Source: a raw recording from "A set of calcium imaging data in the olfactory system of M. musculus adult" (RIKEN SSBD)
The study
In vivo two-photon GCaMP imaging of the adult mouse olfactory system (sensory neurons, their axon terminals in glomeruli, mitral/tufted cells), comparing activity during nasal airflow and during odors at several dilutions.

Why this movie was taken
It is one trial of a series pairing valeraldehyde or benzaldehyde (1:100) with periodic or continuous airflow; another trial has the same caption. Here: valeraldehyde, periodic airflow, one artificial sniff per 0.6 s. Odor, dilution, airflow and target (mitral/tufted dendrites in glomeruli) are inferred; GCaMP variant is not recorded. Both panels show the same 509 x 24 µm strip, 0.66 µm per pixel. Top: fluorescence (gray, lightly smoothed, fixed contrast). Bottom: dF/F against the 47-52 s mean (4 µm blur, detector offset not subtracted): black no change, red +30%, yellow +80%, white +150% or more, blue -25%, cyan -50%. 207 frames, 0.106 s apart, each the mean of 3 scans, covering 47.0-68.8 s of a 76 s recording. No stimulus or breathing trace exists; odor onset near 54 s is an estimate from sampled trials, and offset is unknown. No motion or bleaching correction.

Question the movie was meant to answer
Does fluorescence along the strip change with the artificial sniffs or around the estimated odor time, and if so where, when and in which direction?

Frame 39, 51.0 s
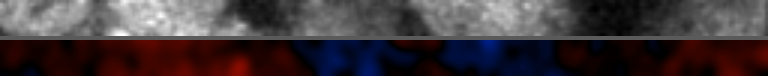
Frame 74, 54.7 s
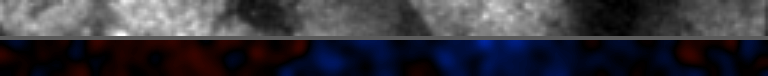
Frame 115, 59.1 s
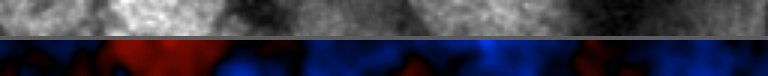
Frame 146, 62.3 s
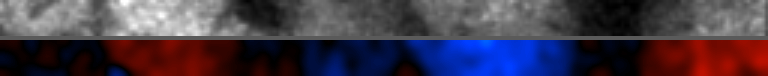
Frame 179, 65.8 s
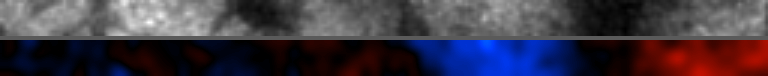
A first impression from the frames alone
Odor lowers calcium and nearly removes the airflow rhythm, reversibly. Seen: glomerulus 3 becomes fairly uniformly negative from about 55.1 s, remains so until about 61.3 s, then recovers and is positive again in later cycles (65.6, 67.5 s). The notes record loss of its sniff swing and return within about a sniff. Inference: valeraldehyde could antagonise or lower activity of its airflow-responsive sensory neurons, or act through presynaptic inhibition. The temporary loss also argues against constant mechanical focus motion as the sole source of its rhythm.

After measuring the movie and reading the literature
An odor quiets one glomerulus and its rhythm
While valeraldehyde is present (2 of 2 trials with sniff-like airflow), one spot in a mouse's smell center falls below its resting calcium level and loses about 70-75% of its sniff rhythm, and both return within about one sniff after the response ends.

What cannot be tested comes first. There is no sensory-terminal imaging, blank trial, dilution series or drug, so the cause is open. The test I could add, whether a calcium floor explains the rhythm loss, came out against my first reading.

Glomerulus 3 (g3) pulses with the artificial sniff about 1.67 times a second, nearly opposite in phase to g2. With valeraldehyde, calcium sinks over two to three sniffs to about 18% below baseline and rhythm amplitude falls from 11.1% to 3.4%. Windows before and after never go below 10.6%; all 8 tiles show it, and level and swing return within about a cycle at 61.4 s. The drop occurs in 3 of 3 valeraldehyde trials and the rhythm loss in 2 of 2 periodic ones. All come from one field of view. A small rhythm remains, and g1, g2 and g5 also lose 21-42% of theirs, so g3 is the extreme of a wider weakening.

Projection, averaging or excerpting did not produce it. Three-scan averaging at 0.106 s gives nearly six frames per sniff and treats all periods alike; the gray panel shows it without the dF/F display; neighbors in the same frames keep pulsing. In-plane motion is negligible. The excerpt starts at 47 s, so earlier fluctuations are unseen.

With benzaldehyde, g3's mean falls in 2 of 2 periodic trials but its rhythm is lost in 0 of 2. At a matched mean near -17%, benzaldehyde leaves 8-11% amplitude, valeraldehyde 2-4%. This speaks against a simple floor, but not decisively: benzaldehyde pulses excite g3 under continuous airflow and may supply a rhythm.

I therefore prefer removal or veto of g3's drive, lowering level and rhythm together, at about 55%. Bulb inhibition and sensory-neuron inhibition remain nearly equal. Inhibition scaled to total activity fits poorly, as benzaldehyde drives g1 and g2 harder. Presynaptic GABA-B action is less likely, being described as largely within a glomerulus. The reader's point holds that constant focus motion cannot be the sole source of the rhythm.

The probable source, Iwata et al. 2017, was not readable; the file name suggests Figures 8 and S8 plot this series. The nearest paper opened, PMC3578271, describes odor-inhibited bulb cells that stop firing, recover fast and rebound. What is left is an odor-specific loss of airflow rhythm in one glomerulus: a clean case of a known kind.

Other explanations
The first two rivals concern site and the floor account above concerns why the rhythm goes, so the percentages are not one list.

1. Sensory-neuron inhibition: valeraldehyde lowers basal or airflow-driven firing of g3's receptor type. For: odor-specific, level and rhythm fall together, rebound. Against: no sensory terminal data; benzaldehyde shows that mean and rhythm can change separately. About 40%.

2. Lateral or feed-forward inhibition in the bulb. For: neighbor g4 is driven, and g3 crosses a threshold about 0.4-0.5 s after g4 in both periodic trials, then deepens over 2-3 sniffs. Against inhibition scaled to total activity: benzaldehyde drives g1 and g2 far more (about +40%, +95 to +120%) without removing g3's rhythm in 2 of 2 trials. Selective connections remain possible. About 50%, including the next item.

3. Presynaptic GABA-B inhibition, a subtype of 2. A 2020 paper cites earlier work that it is largely within a glomerulus, and g3 shows no excitation. About 5%.

4. Odor-driven excitation in opposite phase cancelling the rhythm: predicts a raised or unchanged mean; the mean falls in 3 of 3. Could still combine with inhibition. About 5%.

5. Motion or focus: in-plane shift tiny, neighbors keep rhythm. Below 3%. Constant focus motion cannot be the sole source of the rhythm, as the reader said.

6. Valve or added flow: no blank opened; benzaldehyde, presumably delivered alike, removes the rhythm in 0 of 2. About 3%.

7. Light from neighbors: may explain part of the residual (correlation with g4 0.32 and 0.48 during odor), not the loss.

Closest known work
Nearest: PMC3578271 (passages opened). Mouse juxtaglomerular cells 'INHIBITED' by odor: ongoing firing falls by a median 88% (n = 7), calcium falls, recovery is fast with rebound in 4 of 7, and one glomerulus-scale decrease is marked. Same: reversible drop of ongoing activity, rebound. Differs: synthetic dye, juxtaglomerular cells, no airflow-rhythm measure seen. Left as new: loss of 70-75% of an airflow rhythm in one mitral/tufted glomerulus with one odor and not another, in one field of view.

PMC11908152 (passages opened): mitral/tufted glomeruli in awake mice suppressed by odor, modeled with inhibition between glomeruli. No airflow-rhythm measure seen.

PMC6597857 (passages opened): artificial inhalation; cites about a third of mitral/tufted cells suppressed by odor; inhalation-linked suppression in 9% of mitral and 2% of superficial tufted responses. Single inhalations at 0.25 Hz.

PMC3027679 (passages opened): rat units sorted into sniff-synchronized, unsynchronized and silent patterns with and without odor under controlled airflow. Single units.

PMC7335155 (passages opened): sensory-neuron antagonism; inhibitory responses easier to detect in glomeruli than in cell bodies. Cites Inagaki et al. 2020, which a check did not return.

PMC13116878 (passages opened): basal glomerular activity, partly airflow-driven, lets odors act by graded decreases.

PMC7378796 (passages opened): sniff-locking in sensory and output neurons.

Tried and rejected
Floor account: demoted from my first choice after the matched-level test. Reading the benzaldehyde rhythm as simply the surviving airflow rhythm: not safe, because g3's phase relative to g4 moves from -87 and -109 degrees to about -175 during benzaldehyde, though g4 itself shifts. A first registration call failed on an unsupported option (redone in 16). A first onset script stopped at an index error (redone in 23). Threshold onsets are rough and sniff-phase dependent. Light from g2 rejected for the residual (negative correlation). Left and right halves of g3 do not differ. Dark gaps were not used as controls, since low signal inflates their percentages; they show rhythm too. Larger x-shifts in continuous-flow movies (to 1.2 display pixels, about 0.3 um) are too small to explain a drop across all tiles.

